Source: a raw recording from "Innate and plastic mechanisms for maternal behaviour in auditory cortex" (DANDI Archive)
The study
Mouse pups away from the nest emit ultrasonic distress calls, and virgin females can come to retrieve them while co-housed with a mother and litter. The authors imaged calcium in excitatory or inhibitory neurons of female auditory cortex during tones, pup calls and altered calls, to ask how much of the cortex's sensitivity to calls is innate and how experience and oxytocin shape it.

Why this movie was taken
It is one of many recordings following mice from baseline through co-housing, with retrieval tested every 12 h. Mouse NV25 (C57BL/6), a co-housed virgin, was imaged 24 h before her first retrieval. Pitch-shifted versions of a pup call were played; the file label suggests call p26 (listed as prototypical) shifted by 3, 6 and 12 semitones. Sound times are not stored. Two-photon imaging in vivo, one grey panel: a calcium indicator (type not recorded) in inhibitory neurons brightens as calcium rises with firing. About 3.9 frames/s; 59.14 s excerpt (raw frames 193-426 of 980). Running mean of 3 frames (0.8 s) and light smoothing blur fast changes; fixed contrast, gamma 0.7; no motion or bleaching correction. Scale not recorded; orientation may be rotated or mirrored. The excerpt was not chosen for its content and may be uneventful.

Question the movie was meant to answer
Do inhibitory neurons change brightness while pitch-shifted calls are played, and if so which cells, when and how strongly?

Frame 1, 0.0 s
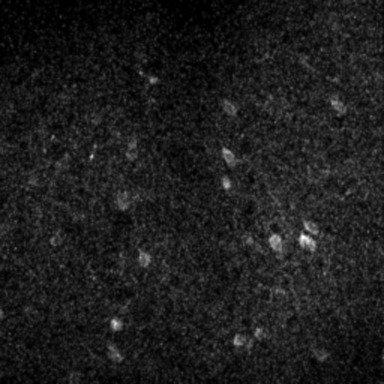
The labelled cells are inhibitory interneurons in the auditory cortex of an awake-or-anaesthetised (not stated) virgin female, one day before she first retrieves a pup. They make up a minority of cortical neurons, roughly a fifth in mouse cortex [PMC10107844], which fits the sparse scatter of about twenty somata here; the unlabelled space between them is mostly excitatory cells, glia and neuropil, and the small dark gaps are probably unlabelled somata or vessels. When sound-driven input makes an interneuron spike, calcium enters through voltage-gated channels and the indicator brightens, then dims over a second or so as calcium is cleared, while the GABA it releases restrains its neighbours. Playing a pup call at shifted pitch asks how broadly this inhibition responds around the natural call, and so how it might shape what the cortex accepts as a call.

Several somata, including the upper-right cell and the left-hand cell of the small pair near the lower edge, show a brighter rim around a dimmer centre, as expected if the indicator is kept out of the nucleus and the cells are healthy. The lower cell of the touching pair in the bright trio is brightest and many others are faint, but a single frame cannot separate firing from indicator expression or depth, so this is only a starting level against which to judge change.

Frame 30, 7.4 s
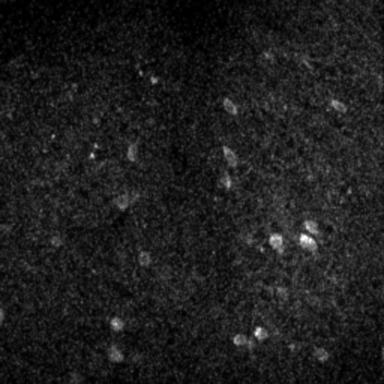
One interneuron, the right-hand cell of the small pair near the lower edge, has probably fired a brief burst. It stayed dim through 4.9 s, rose by 6.1 s, peaked near 6.7 s at about three times its starting level, and is already coming down at 7.4 s, while the neighbour almost touching it changed much less. A rise in one cell beside a steadier one suggests that spikes are admitting calcium there, rather than the whole area brightening. Without sound times, this could be a call response or spontaneous firing.

Tissue movement makes this less certain. Near 4.9 s the cells slid together by a small fraction of a soma's width, and the bright trio, the lower-left cell and several others dimmed while a faint cell beside the trio became clearer. That fits the brain shifting slightly, in depth as well as sideways, better than a shared silencing. The modest gains in the trio by 7.4 s are partly recovery from this shift and cannot be assigned to firing, and most interneurons show no convincing response.

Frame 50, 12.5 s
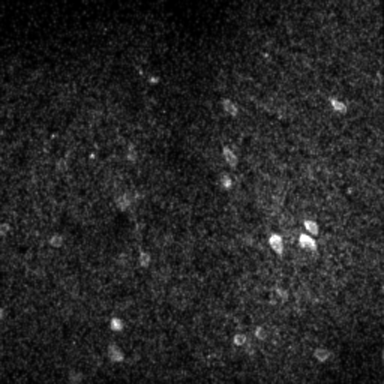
The interneuron that fired near 6.7 s has returned to its resting level. It faded over about two to three seconds, as expected when firing stops and pumps clear calcium. Both cells of that pair blurred near 10 s, but when its neighbour came back as a crisp ring at 12.5 s, this cell stayed dim, so tissue movement alone does not explain the fall.

Two other rises follow. The compact lower-left interneuron climbs steadily from about 8.4 s and has doubled by 12.5 s, so it has probably begun a sustained bout. Then all three cells of the bright trio step up between 11.8 and 12.5 s, the upper one by nearly half, together with the upper-right interneuron. The haze around the trio lifts by about a third at the same moment, as expected if many fine inhibitory processes also take up calcium. Somata keep their places and outlines, which favours calcium entry over a depth shift. Shared input, perhaps a call or a change in arousal, could recruit them together. The upper spindle-shaped cells do not join and the elongated cell to their left fades, so the rise is selective among somata.

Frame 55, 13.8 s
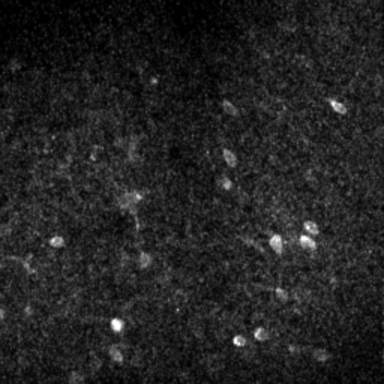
Calcium has probably risen in the dendrites and fine processes around the left-hand interneurons, about a second after the trio's rise. A branched process, probably a dendrite, lights up from 12.8 s, is clearest around 13.3-13.6 s and is fading by 13.8 s, while a thin process joining the broad, hazy soma to the one below it brightens in parallel. The haze over the same half of the tissue rises by about half. Neurites cannot grow this fast, and a depth shift would not be expected to raise so much neuropil while nearby somata hold their places. In another recording of this same field the same two processes light up during similar neuropil surges, which also favours calcium. A few fine specks dim at 13.3 s and the tissue begins to slide slightly by 13.8 s, so some movement is superimposed.

Firing spreads to more somata. The bright lower-left interneuron strengthens by half while keeping its compact shape, the small ringed interneuron above the branched process more than doubles, and both cells of the small lower pair rise after 13.3 s.

The trio and the haze around it dim meanwhile, as calcium is cleared from their earlier rise, while the upper-right interneuron stays bright. The active group has therefore moved from one side of the imaged tissue to the other.

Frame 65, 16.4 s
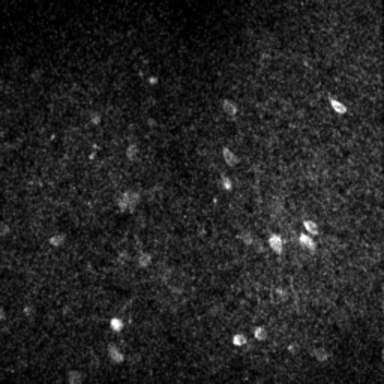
The lower-left interneurons are passing through a shared bout. The compact lower-left cell peaks near 14.8 s, the small ringed interneuron at the left near 14.1 s, and the left-hand cell of the small lower pair near 15.1 s, at about three times its usual level. They then part company: the ringed cell loses half its signal by 15.9 s, the lower-left cell eases by about a fifth, and the lower-pair cell holds a plateau to 16.4 s. Such different falls fit cells that stop firing at different times better than one common displacement.

The tissue does slide slightly near 14.3 s and comes back by about 15 s, so movement may add to the ringed cell's fall. The branched process is gone by 14.3 s and the thin one below the hazy soma fades by 15.1 s, after the surrounding haze has dropped, as expected when calcium clears from fine processes.

Between 15.9 and 16.4 s a new group brightens together: the upper-right interneuron by half, the trio's upper cell by a third or more, and the soma below the spindle-shaped cells, while the haze around the trio lifts. The tissue is almost still at this moment, so shared input is the likelier cause, though the cells also sharpen a little.

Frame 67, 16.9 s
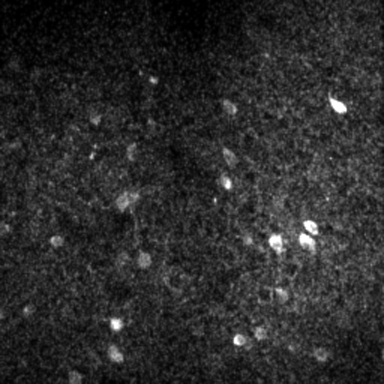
Much of the inhibitory network is now firing together. From 16.4 to 16.9 s the haze of fine inhibitory processes rises on both sides of the tissue, by half or more above its level a second earlier, and most somata rise with it. The trio's upper cell and the upper-right interneuron more than double, the soma below the trio triples, and the soma below the spindle-shaped cells, the hazy soma and the cell beneath the lower-left one roughly double. A broad input reaching many interneurons at once, such as a call, a burst of local excitatory activity or a change in arousal, could drive this; without sound times these cannot be told apart.

A few cells stand outside it. The lower spindle-shaped cell does not change, the lower-left bright cell and the left-hand cell of the small lower pair hold the levels left from their own bouts, and its right-hand cell dims. Because these stay flat while neighbours climb, a general brightening of the image is not the cause.

The cells hardly move during the rise, and the thin process below the hazy soma lights up with the haze, so calcium explains the change better than a depth shift. The upper-right cell reaches display saturation, so its true peak is hidden.

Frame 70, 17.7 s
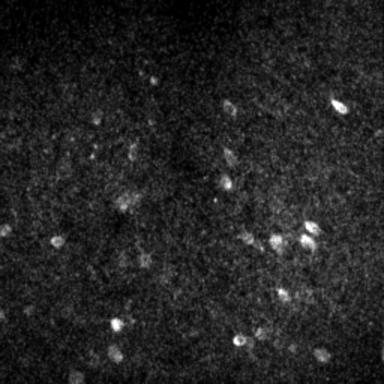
The shared bout crests near 17 s and is already subsiding as firing stops and interneurons clear calcium. The haze is brightest at 16.9-17.2 s and has lost about half of its rise by 17.7 s. The trio's left cell falls soonest, its lower cell a little less, and its upper cell and the upper-right interneuron hold to 17.2 s before easing. Fine processes emptying before somata is what their high surface-to-volume ratio would allow, and the thin process below the hazy soma fades with them.

Some cells join late. The faint neighbour beside the trio more than doubles, peaking near 17.4 s with a defined body and a short process, and the soma below the trio and the lower-right interneuron are also brightest near 17.2-17.4 s. Half a second's delay would suit cells recruited through the local circuit or slower to load with calcium. The tissue drifts slightly over this interval, and the faint neighbour also cleared near 4.9 s when the tissue really moved, so part of its gain may be focus.

The lower-left interneuron barely changes.

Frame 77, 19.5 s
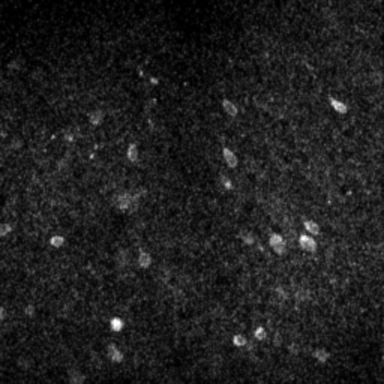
The network is returning to rest after the shared bout. The haze is back near its earlier level by 18.4 s, so the surge in fine processes lasted about two seconds, while somata clear more slowly. The trio's upper cell and the upper-right interneuron lose about 40-50% of their brightness by 19.5 s, the trio's left cell about a third, and its lower cell less. The soma below the trio drops quickly by 17.9 s, then is almost lost by about 19 s, which suits calcium being pumped out of a cell with little resting fluorescence.

The left-hand cell of the small lower pair gives up a third of its brightness, ending the plateau it had held since about 15 s. Its right-hand neighbour does the opposite, strengthening mainly after 18.9 s. This repeats the contrast seen at 6-7 s and makes renewed firing in that one cell likely, though its ring also sharpens. The lower-left interneuron and the small ringed cell at the left stay bright, so their activity outlasts the shared event.

The lower spindle-shaped cell and the elongated cell to its left gain modestly clearer outlines, so a slight shift in depth probably accompanies the decline without explaining it.

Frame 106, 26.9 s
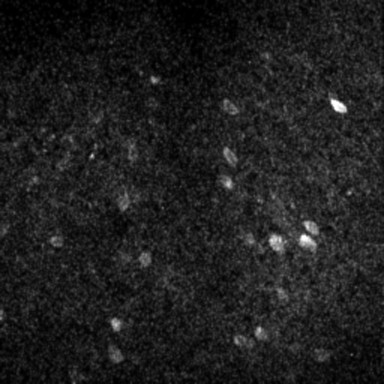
The upper-right interneuron is probably firing repeatedly, and it is now the best single-cell candidate for activity. It dips at 22.0 s, climbs through 23.0 s to a strong level by 24.3 s, and is still bright at 26.9 s while keeping much the same tapered outline. A plateau of several seconds outlasts one brief transient, so renewed spikes probably keep admitting calcium. Whether calls drive it is unknown.

The rest of the network falls quiet first. By 22.0 s the trio is near its level at the start, and the bright lower-left cell and the small ringed interneuron have lost more than half their signal, as expected when firing lapses and calcium is cleared. A limited group then revives near 23.5-24.5 s: the right-hand cell of the lower pair nearly doubles, the lower-left cell and the ringed cell partly recover, and the soma below the trio and the trio's faint neighbour strengthen, with little change in the haze. These rises subside again by 26.9 s in most of them.

The trio recovers partly by 26.9 s with sharper outlines, so focus may contribute to that gain.

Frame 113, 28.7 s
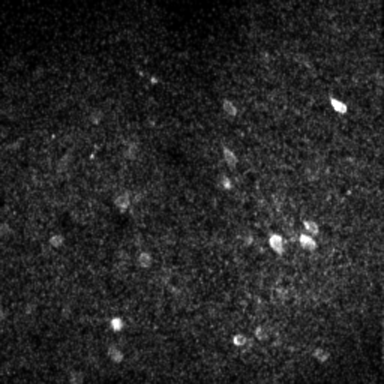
A second shared bout has begun, smaller than the one at 16.9 s. The lower-left cell doubles from about 28.2 s while staying compact and in place, reversing its decline, and the left cell of the small lower pair more than doubles. Its rim brightens while its centre stays dark, as expected if calcium rises in cytoplasm around a nucleus that excludes the indicator.

The trio's left cell gains about half, its lower neighbour less, and the hazy soma, the upper spindle-shaped cell and the lower-right interneuron rise with them. The haze lifts by a quarter or more on both sides, probably from active inhibitory processes. The tissue is unusually still here, so calcium entry explains these changes better than movement, although the trio's left cell had already taken on a tapered outline by 27.6 s. A call, local excitatory activity or arousal could provide shared input.

Recruitment is not general: the lower pair's right-hand cell dims, and the soma below the trio and the lower spindle-shaped cell stay level. The upper-right interneuron holds its plateau.

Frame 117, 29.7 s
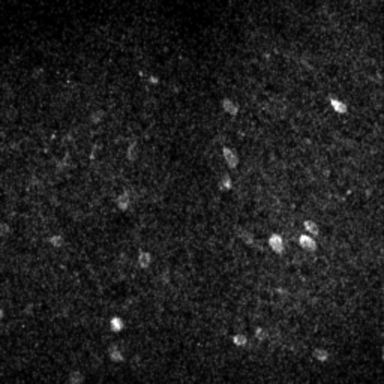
The shared rise of 28.7 s is ending, as firing slows and the interneurons pump calcium back out. The haze falls first, back near its resting level by 29.7 s, and the trio's left and lower cells fade from about 29.2 s while keeping their positions and much of their shape. The left cell of the small lower pair loses its bright rim over the same period, and the upper-right interneuron begins to come off its plateau. Such a short-lived rise suits a brief shared input, though without sound times a call cannot be assigned.

The lower-left interneuron runs slightly behind the others. It goes on climbing to about 29.2 s and then gives back roughly a fifth, so its spiking may have lasted longer or its calcium may clear more slowly. The soma below the hazy cell holds its rise and the lower-right interneuron is still near its highest, so the bout does not end everywhere at once. The cells hardly move, and the spindle-shaped cells change little, which leaves small role for a depth shift.

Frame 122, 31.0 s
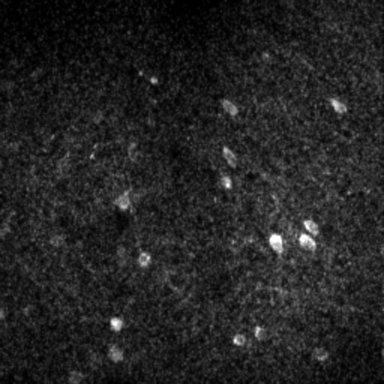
The upper-right interneuron is probably ending its long bout of firing. It fades stepwise from 30.0 s while keeping its tapered outline, as expected when spikes stop adding calcium and pumps clear what is left. Its plateau had lasted since about 24 s.

The rest of the network moves the opposite way, in another shared rise about two seconds after the last. From 30.5 s the haze lifts on both sides, the trio's left cell gains about a quarter and its upper cell nearly half, and the soma below the spindle-shaped cells and the right-hand cell of the lower pair also brighten. The strongest response is on the left, where the hazy soma and especially the soma below it become clear bright rings. Renewed local firing would raise calcium in both somata and fine inhibitory processes like this. The upper-right cell is therefore not tied to the drive that recruits most of its neighbours.

A depth shift is a weaker explanation. The cells stay in place to within a small fraction of a soma, and gains in so many separate cells and in the haze would have to coincide. The faint cell beside the trio does lose contrast, so focus or the brighter surroundings may play a part there.

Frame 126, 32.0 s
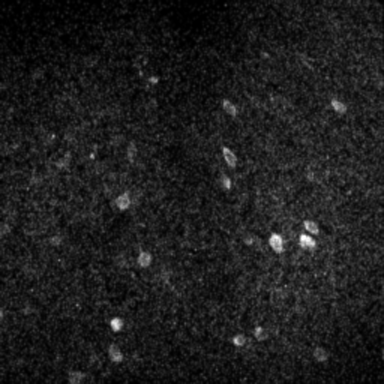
The shared rise of 31.0 s is dying away as firing stops and calcium clears. The haze is back near rest by 31.7 s, the soma below the hazy cell has lost about a quarter of its brightness, and the trio's left and upper cells fall by about a quarter to a third. The trio's lower cell holds its level a little longer, so the three do not clear in step. The right-hand cell of the lower pair and the soma below the spindle-shaped cells fade too. As on the previous occasion, fine processes empty before somata.

The hazy soma left of centre now stands out as a ring, as expected when the blur of active processes around it subsides and the indicator remains in the cytoplasm. A slight change of focus could add to that, but the cells stay in place and the faint neighbour beside the trio is no brighter than before, so there is little sign of the large shift seen near 4.9 s.

The upper-right interneuron keeps dimming with a similar outline and is now close to its starting level, so its long bout has ended. The compact lower-left cell eases only slightly, and no new recruitment is evident.

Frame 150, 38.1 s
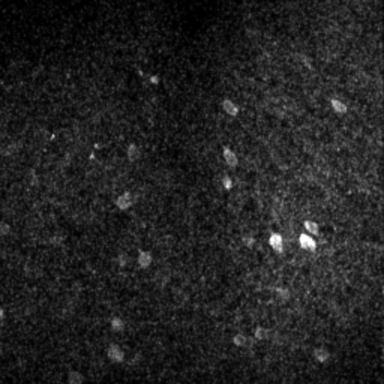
The network goes quiet, then shows two small rises that recruit different cells. By 33.0-34.1 s the trio and the lower-left interneuron have dimmed, partly because calcium is still clearing and partly because the tissue slips a little sideways near 34 s, when the faint neighbour beside the trio fills out.

The first rise comes at 35-36 s. The lower-left interneuron doubles, the small ringed cell at the left and the left-hand cell of the lower pair rise with it, and the hazy soma and the one below it brighten, with a modest lift in the haze. The tissue has settled by then, so shared firing is the likelier cause. The lower-left cell loses about two-thirds of its signal by 37.6-38.1 s and the lower pair also dims, as calcium is cleared. The lower-left cell looks softer as it fades, so focus may contribute.

The second comes between 37.1 and 38.1 s, when the trio's left and lower cells brighten quickly and the haze around them lifts by a third while the lower-left group falls. The two groups thus respond separately. The upper-right interneuron makes only small changes, so its long bout has not resumed.

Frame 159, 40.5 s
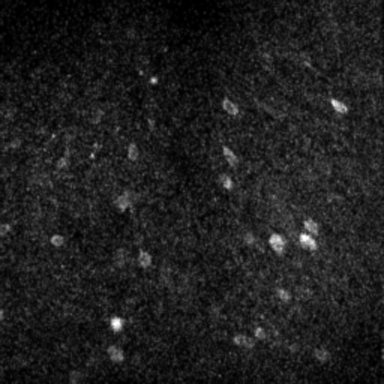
The lower-left interneuron has probably begun a strong new bout of firing. It stays soft and dim through 38.9 s, steps up by 39.4 s and climbs to 40.5 s, when it rivals the brightest trio cell. The soma just below it barely brightens, so the rise is selective, and continued gain over about a second fits calcium building up through repeated spikes. It also becomes more compact, so return to the focal plane may contribute.

The small ringed interneuron at the left reappears over the same period, having been nearly invisible at 38.1 s. These two also faded close together near 20.7-22.0 s, so they may share input or the same displacement.

The trio stays bright, with its left cell turning tapered at 39.4-39.9 s, then dims by 40.5 s as that taper is lost and the surrounding haze falls. Calcium clearance and a depth shift both fit. The upper-right interneuron brightens as the trio fades, again arguing against one common drive, although its outline narrows too.

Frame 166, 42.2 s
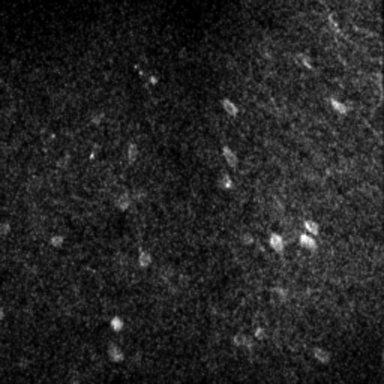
Calcium is probably surging in fine inhibitory processes beyond the upper-right interneuron. A mesh of winding neurites lights up there from 41.7 s and is clear by 42.0-42.2 s, far too fast for growth, and the haze across that corner of the tissue doubles between 41 and 42.2 s. The haze nearer the trio has begun to follow, while the left-hand side has hardly changed, so activity seems to be starting on one side. Local input to dendrites or firing in axons could do this, whether driven by sound or by an internal change.

Somata begin to join. The trio's upper cell gains nearly half, the upper spindle-shaped cell brightens, and the trio's left cell rises a little. The upper-right interneuron first dims to 41.7 s and then turns up again. The cells stay in place and most keep their outlines, which makes a depth shift a weaker explanation than calcium, although the soma below the trio fades and a small change of focus cannot be excluded.

The lower-left interneuron holds until about 41.0 s, then fades modestly while staying compact, consistent with its bout ending.

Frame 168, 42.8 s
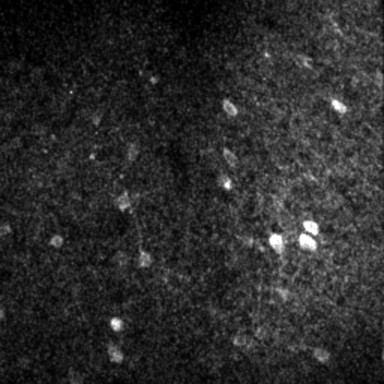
Most of the inhibitory network is now entering the strongest shared bout so far. The haze has climbed steeply on the trio's side and is beginning to rise on the left, continuing the spread from the upper-right corner. The trio's three cells gain about 25-50% in half a second, the upper-right interneuron climbs with them, and the upper spindle-shaped cell, the soma below the spindle-shaped cells, the hazy soma and the lower-right interneuron all rise by a third or more. Rapid spiking loading somata and fine processes with calcium would produce this, and thin processes beneath the trio's left cell now stand out, perhaps dendrites filling with calcium. A call, a burst of local excitatory activity or arousal could supply the shared drive.

Not every cell takes part. The lower spindle-shaped cell is unchanged, the small lower pair does not rise, and the lower-left interneuron gains less than a fifth. That contrast argues against a general change in brightness or focus.

The cells hold their positions. The neurite mesh beyond the upper-right interneuron loses contrast as the haze around it rises. The trio's upper cell fills in at its centre, probably from display saturation, so the true size of its rise is uncertain.

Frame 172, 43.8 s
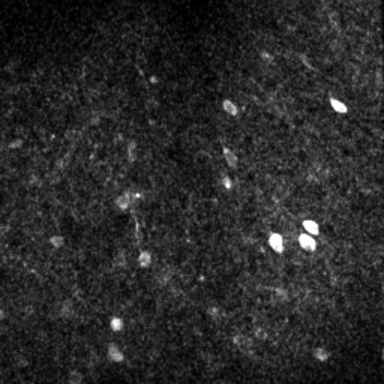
The shared bout reaches its peak. The haze crests at 43.0-43.3 s, when nearly the whole imaged tissue is brighter than at rest, then falls steadily to 43.8 s. Most somata outlast it: the trio and the upper-right interneuron are still at or near their highest at 43.8 s, though display saturation hides their true peaks. Fine inhibitory processes may clear calcium faster than the somata, as their high surface-to-volume ratio would allow.

The upper spindle-shaped cell, the hazy soma, the soma below the spindle-shaped cells and the lower-right interneuron are all brightest near 43.3 s, at two to four times their low levels, so recruitment is broad. The left side runs later. The soma below the hazy cell, the thin process leading to it and a bright spot beside the hazy soma keep gaining to 43.8 s. The same process lit up near 13.3 s, so it is probably a dendrite or axon filling with calcium again rather than a new plane coming into view.

The lower spindle-shaped cell and the small lower pair stay level and the lower-left interneuron changes little, so even this strong event leaves some cells out. The cells remain in place throughout.

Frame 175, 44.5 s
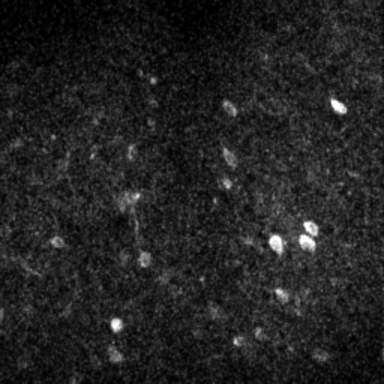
The trio is winding down from the strong shared bout as spiking slows and calcium is pumped out. All three cells dim step by step from 44.0 s while holding their shapes, and the gradual, parallel fall fits clearance from loaded somata. The upper cell's dim nucleus reappears by 44.3 s, so its earlier filled centre was probably display saturation during high calcium rather than a changed plane. The upper-right interneuron eases only slightly and may still be saturated. The hazy soma, the upper spindle-shaped cell and the lower-right interneuron fall with the trio.

Activity has meanwhile moved toward the lower and left cells, as it did at 13-14 s. The branched process at the left lights up again near 44.3 s, about a second after the haze peaked. The lower-left interneuron turns upward, and the left cell of the small lower pair and the soma below the trio brighten while others decline. Late recruitment through the local circuit could produce this order.

The tissue slides slightly at 44.3-44.5 s, so sharper focus may add to the last two. Because this movement follows the surge, it may be the animal's body reacting, but nothing here records that.

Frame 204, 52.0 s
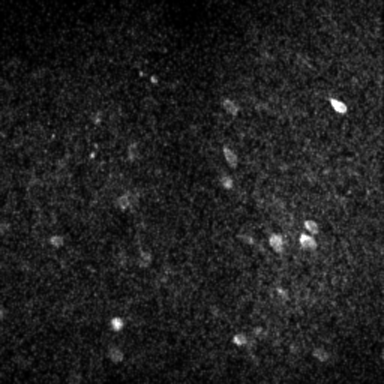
As the trio settles back toward rest, the lower-left interneurons and then the upper-right one fire on their own. The lower-left cell climbs to its brightest of the whole recording so far near 45.2 s and stays strong to about 47 s. The left-hand cell of the small lower pair roughly doubles by 45.8 s and holds for over a second, and the small ringed cell at the left peaks near 47.4 s. These three also rose together at 14-15 s, so they probably share an input that follows the wider bout. The tissue is slightly displaced near 45 s, which could sharpen them but does not account for rises that outlast it.

The trio's upper and left cells lose much of their added brightness by 45.8 s and most of it by 48-49 s, as expected when spiking falls and pumps clear the remaining calcium. The lower cell fades less evenly.

The upper-right interneuron dims to a low near 48.1 s, when its softer centre shows again, but then climbs steadily to very bright by 52.0 s. The trio does not follow, so the drive they may have shared at 42.8 s was at most temporary. That cell's outline becomes more teardrop-shaped as it brightens, so a depth shift may add to the rise.

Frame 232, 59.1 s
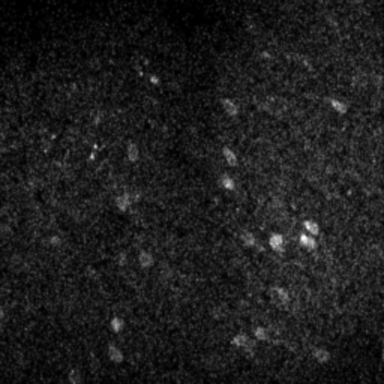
The upper-right interneuron has probably stopped the bout it began after 48 s. It falls steeply between 53.3 and 54.3 s, eases further by 55.6 s, and ends at about a third of its brightness at 52 s, close to its quiet level, while keeping its position and most of its tapered outline. A fast fall followed by a slow one is what pumps clearing calcium would produce once spiking stops. The trio moves the other way, rising modestly near 53.5-54 s with the hazy soma and the soma below the spindle-shaped cells, in a small shared event that barely lifts the haze. Neither a general dimming nor one common drive explains the upper-right cell.

The lower-left interneuron, the small ringed cell at the left and the left-hand cell of the lower pair fade together by 55.6 s. The first partly recovers, while the ringed cell stays weak. The tissue slips slightly near 55.6-56.5 s, when the trio also dips, so displacement contributes but is not the whole account.

Over the excerpt, cells fire both in bouts of their own and in shared surges, of which those near 16.9 and 43 s reach most of the tissue. Without sound times none can be called a call response.

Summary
Auditory cortical interneurons release GABA, restraining neighbouring neurons and so shaping which sounds the cortex passes on. Spiking admits calcium, which brightens the indicator until pumps clear it. This sparse population, in a virgin one day before her first retrieval, shows two kinds of activity: shared surges and bouts in separate cells.

The surges near 16.9 and 43 s reach most somata and the fine processes between them, lasting one to two seconds in the neuropil and longer in somata. The neuropil roughly doubles around the trio and rises by more than half on the left. At 43 s activity begins beyond the upper-right interneuron and spreads toward the left. Smaller surges come near 12.5-13.3, 28.7 and 31 s. A few cells, notably the lower spindle-shaped one, stay flat throughout.

Between surges the upper-right interneuron holds a plateau from about 24 to 30 s and has another bout from about 48 to 53 s. The lower-left interneuron, the small ringed cell and the left cell of the lower pair tend to rise together, most clearly at 14-15 and 45-47 s.

The tissue moves a little, most near 4.9 s, which leaves some small changes ambiguous. It does not explain the surges, during which cells stay in place.

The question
The movie answers this partly. Inhibitory neurons do change brightness, and most do so at least once: the trio, the upper-right cell, the upper spindle-shaped cell, the hazy soma and others near 16.9 and 43 s, the upper-right cell alone at 24-30 and 52 s, and the lower-left group at 14-15, 35-36, 40.5 and 45-47 s. The rise at 43 s is the strongest and broadest.

Many somata brighten two- to sixfold over their quiet levels. Saturation in the upper-right cell and the trio hides their peaks, so cells cannot be ranked reliably. Without sound times, no rise can be assigned to a call, a particular pitch shift or spontaneous activity, so tuning, call responsiveness and any effect of co-housing remain unanswered.

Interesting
1. Surges recruit most of the field at irregular intervals, and another recording of the same cells shows two more. They could be responses to some of the sounds, bursts of local excitation or changes in arousal; in mouse auditory cortex, arousal raises activity in some interneurons and lowers it in others [PMC10216262]. I am fairly sure they are calcium, and unsure of the cause. Aligning them to sound times, pupil and running, with silent trials, would decide.

2. Fine processes light up for about a second (13.3, 42.2 and 44.3 s), and two of them do so again in that second recording. Interneuron dendrites elsewhere show both local and cell-wide calcium events [PMC6428725]. I am moderately confident that these are dendrites or axons filling with calcium. Reconstructing which soma each belongs to would show whether the signal is synaptic or back-propagated.

3. The lower-left group peaks one to two seconds after the surges at 13 and 43 s, when the tissue also slides slightly. Late recruitment, or movement of the animal, could link them. My confidence is low. A calcium-insensitive second label with body tracking would separate these.

